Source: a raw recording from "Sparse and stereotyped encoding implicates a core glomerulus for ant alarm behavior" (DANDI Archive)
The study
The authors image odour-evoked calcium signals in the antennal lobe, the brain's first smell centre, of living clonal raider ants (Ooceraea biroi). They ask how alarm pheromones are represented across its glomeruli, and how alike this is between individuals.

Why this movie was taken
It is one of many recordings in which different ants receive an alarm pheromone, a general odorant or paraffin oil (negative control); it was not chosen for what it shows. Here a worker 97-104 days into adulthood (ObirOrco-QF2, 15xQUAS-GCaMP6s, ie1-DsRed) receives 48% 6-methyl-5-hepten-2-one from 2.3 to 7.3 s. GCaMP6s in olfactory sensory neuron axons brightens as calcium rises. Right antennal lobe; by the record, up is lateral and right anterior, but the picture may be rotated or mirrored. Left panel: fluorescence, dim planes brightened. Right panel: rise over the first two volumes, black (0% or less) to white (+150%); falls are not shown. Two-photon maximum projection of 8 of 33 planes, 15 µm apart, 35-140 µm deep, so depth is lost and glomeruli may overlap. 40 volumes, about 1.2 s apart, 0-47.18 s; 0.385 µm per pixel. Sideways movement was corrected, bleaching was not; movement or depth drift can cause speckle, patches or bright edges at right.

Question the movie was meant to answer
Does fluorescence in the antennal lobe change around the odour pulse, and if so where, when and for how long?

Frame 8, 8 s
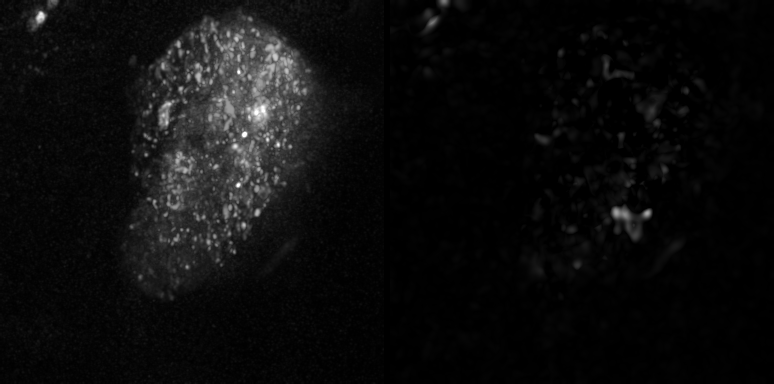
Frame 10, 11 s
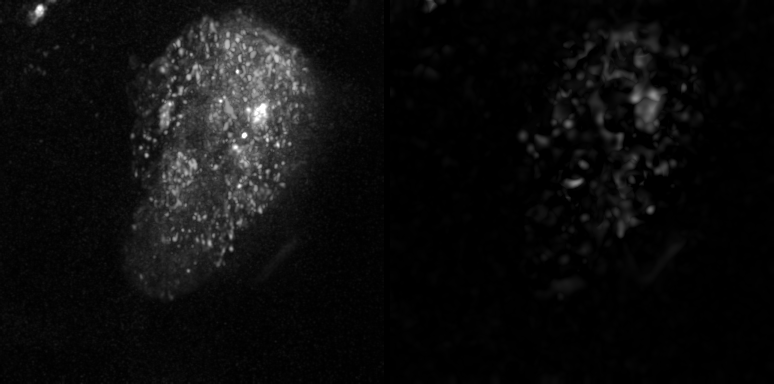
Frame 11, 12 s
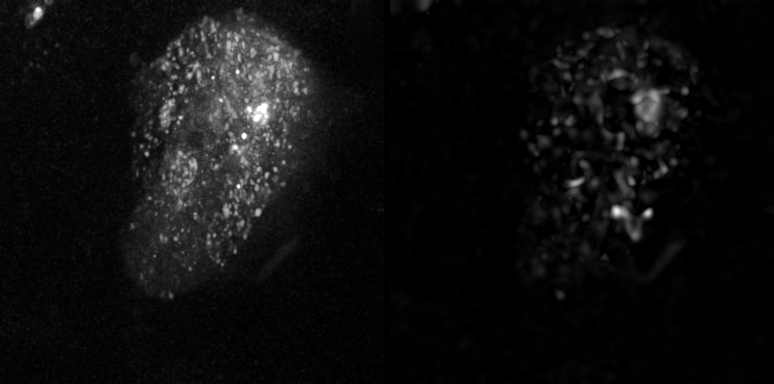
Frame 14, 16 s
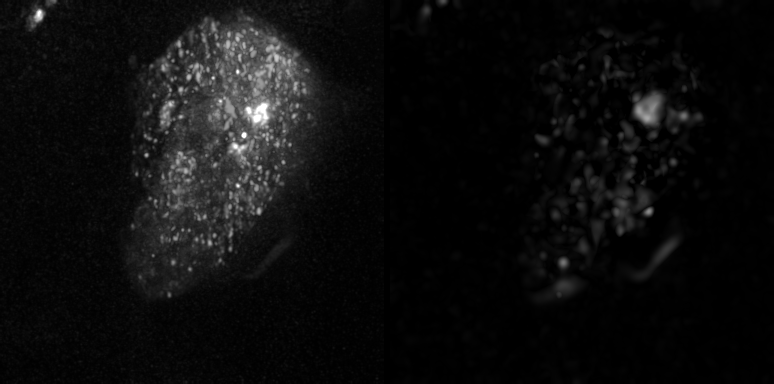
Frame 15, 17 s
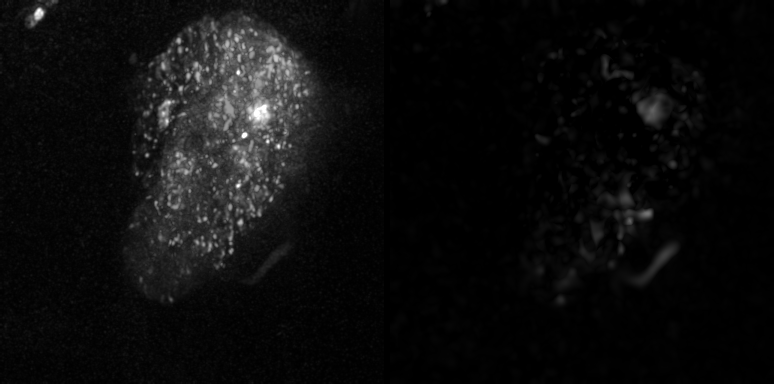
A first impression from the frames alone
One glomerulus-like territory brightens late and outlasts the odour by nearly 30 s. Seen: a faint haze at 8-10 s (frames 8-9), a compact patch at 11 s, a peak near 100% at 19 s, and a rise of about 20-30% still present in the quiet volumes at 17, 28 and 35 s, against a few per cent during the pulse. The notes report the same place brightening in another recording of this ant with the same ketone. Inference: calcium stays raised in one glomerulus's sensory axons, through lingering odour, slow receptor shut-off or sustained firing. The growth continues for about 12 s after the valve closes, which is longer than delivery delay alone readily explains. Depth shifts clearly change its size.

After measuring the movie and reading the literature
Ant smell centre glows long after alarm scent
In four of four recordings from three ants, a five-second puff of one alarm scent was followed by a small bright spot in the ant's smell centre that stayed bright for 20 seconds or more after the puff, though whether the scent itself lingered was not measured.

The decisive tests could not be run: no paraffin oil trial, calcium-insensitive marker, full 33-plane registration or odour measurement was available. What follows separates what is seen from its cause.

A worker ant received five seconds of the alarm pheromone 6-methyl-5-hepten-2-one while calcium was imaged in the sensory axons entering the antennal lobe. One rounded territory hardly changed during the pulse (about 4%), was at 12-13% just after closure, passed 40% at 11 s and stayed above its surroundings.

The tissue moves, and the tall peaks at 19 and 31 s fall together with speckle over the whole lobe (Spearman 0.79). In the six quietest later volumes the territory still shows 34-40% at 17-28 s and 24% at 35 s, and none of 263 other discs equals it in either panel. The margin in the fluorescence panel is narrow, and with looser selections one disc elsewhere matches or exceeds it. So the patch is real, but growth until 19 s is not secure here. The maximum projection and the two-volume baseline inflate the peaks; they do not explain a compact patch in quiet volumes.

A patch outlasting the pulse appears in 4 of 4 ketone recordings from three ants. Mostly late onset is clear in 2 of 4. A secure climb for 30 s is seen in one: an almost motionless ant, about 3% at 7.3 s, 64% at 19 s, 113% at 39 s. A third ant, followed for 141 s, peaks near 25 s and is at baseline by about 90 s. In this ant's own repeat the same place stays bright, but with movement (Spearman 0.89). I do not claim the same glomerulus in each ant.

With 3% 4-methyl-3-heptanone the aligned place stays at 0-10%. Yet that movie has a broad late haze elsewhere, 48% at 19 s, without a rise in the fluorescence panel. Its dose was 16 times lower. Absence at this place is shown once; ketone-specific slowness is not shown.

That the rise is odour-evoked calcium is a strong inference (85%). Why it lasts is open: at 48% the ketone may linger or arrive slowly, which I rate likeliest; receptors may shut off slowly or neurons keep firing. Slow clearance alone fits poorly with the one clean climbing trace.

The source paper could not be opened and may already plot this. The nearest work I read, in fly receptor axons, finds prolonged responses, in most glomeruli over within 20 s. What remains is an unusually long case of a known kind. The decisive experiment is odour concentration at the antenna with oil trials in the same ants.

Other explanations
1. Depth or sideways movement. Seen as a contributor (Spearman 0.79 in main, 0.89 in rec_16005333). Against it as the whole cause: rise remains in quiet volumes of both panels in 4 of 4 ketone movies and is smooth in the nearly still one. About 8%.
2. Spontaneous or slow activity unrelated to odour. For: no oil trial; one patch in rec_16003881 brightens at about 100-120 s; pupal sensory neurons are spontaneously active (PMC13733831, abstract). Against: 4 of 4 rises follow the pulse, same place twice in one ant. About 6%.
3. Slow arrival and washout of odour (a cause of persistence, not an artefact). For: very high dose; onset after closure in 2 of 4; late haze after another odour in the same ant; patches in rec_16003881 that begin at about 18 s. Against: in rec_16003881 one patch is already at 78% at 7.3 s, so the ketone can arrive within the pulse. About 55% as the main reason.
4. Response to the air switch. Against: absent at the aligned place with 4-methyl-3-heptanone. One movie, so about 3%.
5. Bleaching or display scaling. Against: bleaching lowers signal; both panels rise. Under 1%.

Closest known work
Nearest opened: PMC5960692 (passages). Drosophila receptor-neuron axons, near-rectangular pulses checked by photoionization detector; responses sorted into on, off and prolonged (prolonged 27%, median), yet in most glomeruli positive responses reached baseline within the 20 s recorded. Same: axonal calcium outlasting odour. Left as new: duration of 20 s or more, in an ant, for this ketone, and in one clean recording a continued climb.
PMC11265976 (passages): same group, ant line and method; other pheromones, not this ketone. Reports 3-hexanone responses in glomerulus PGb that decline more slowly in old ants. It says ants were first checked with paraffin oil for a constant baseline, and that trials with motion artefacts were excluded; that is the later study's protocol.
PMC10334690 (tried, not readable): the source, same recordings; may already contain this.
PMC13733831 (abstract only): spontaneous calcium in pupal sensory neurons of this ant.
PMC11449909, PMC13066794 (abstracts only): offset and post-odour coding in moths, locusts and mice.
PMC9941220 (opened): no match for the ketone's name.
Ultra-prolonged mosquito CO2-neuron activation: memory lead; the search did not return it.

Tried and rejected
Could the processing have produced it? The right panel takes the largest rise among 8 planes over a two-volume baseline, which favours positive speckle and turns depth shifts into rises; it does make the 19 and 31 s peaks larger. It cannot alone give a compact patch above every other disc in quiet volumes, where all discs share the bias. The left panel is also a maximum projection, so it is not fully independent. In rec_16003881 one volume in three was kept and the second baseline volume falls in the pulse, so its rise is underestimated and its onset coarse. Patches there and in the other movies were chosen as the strongest, hence the comparison with all other discs.
Rejected: drift as the whole cause; bleaching (wrong sign); the 19 s peak as the true maximum; the same glomerulus in all ants (in rec_16003881 the strongest patch lies at the other side, (189,169)); my own first statement that rec_16005333 shows secure onset within the pulse; ketone-specific lateness (late haze with 4-methyl-3-heptanone). rec_15993519 dropped as a negative: its strongest patch (97% at 25 s) follows movement and 42 of 301 discs match its left-panel value.

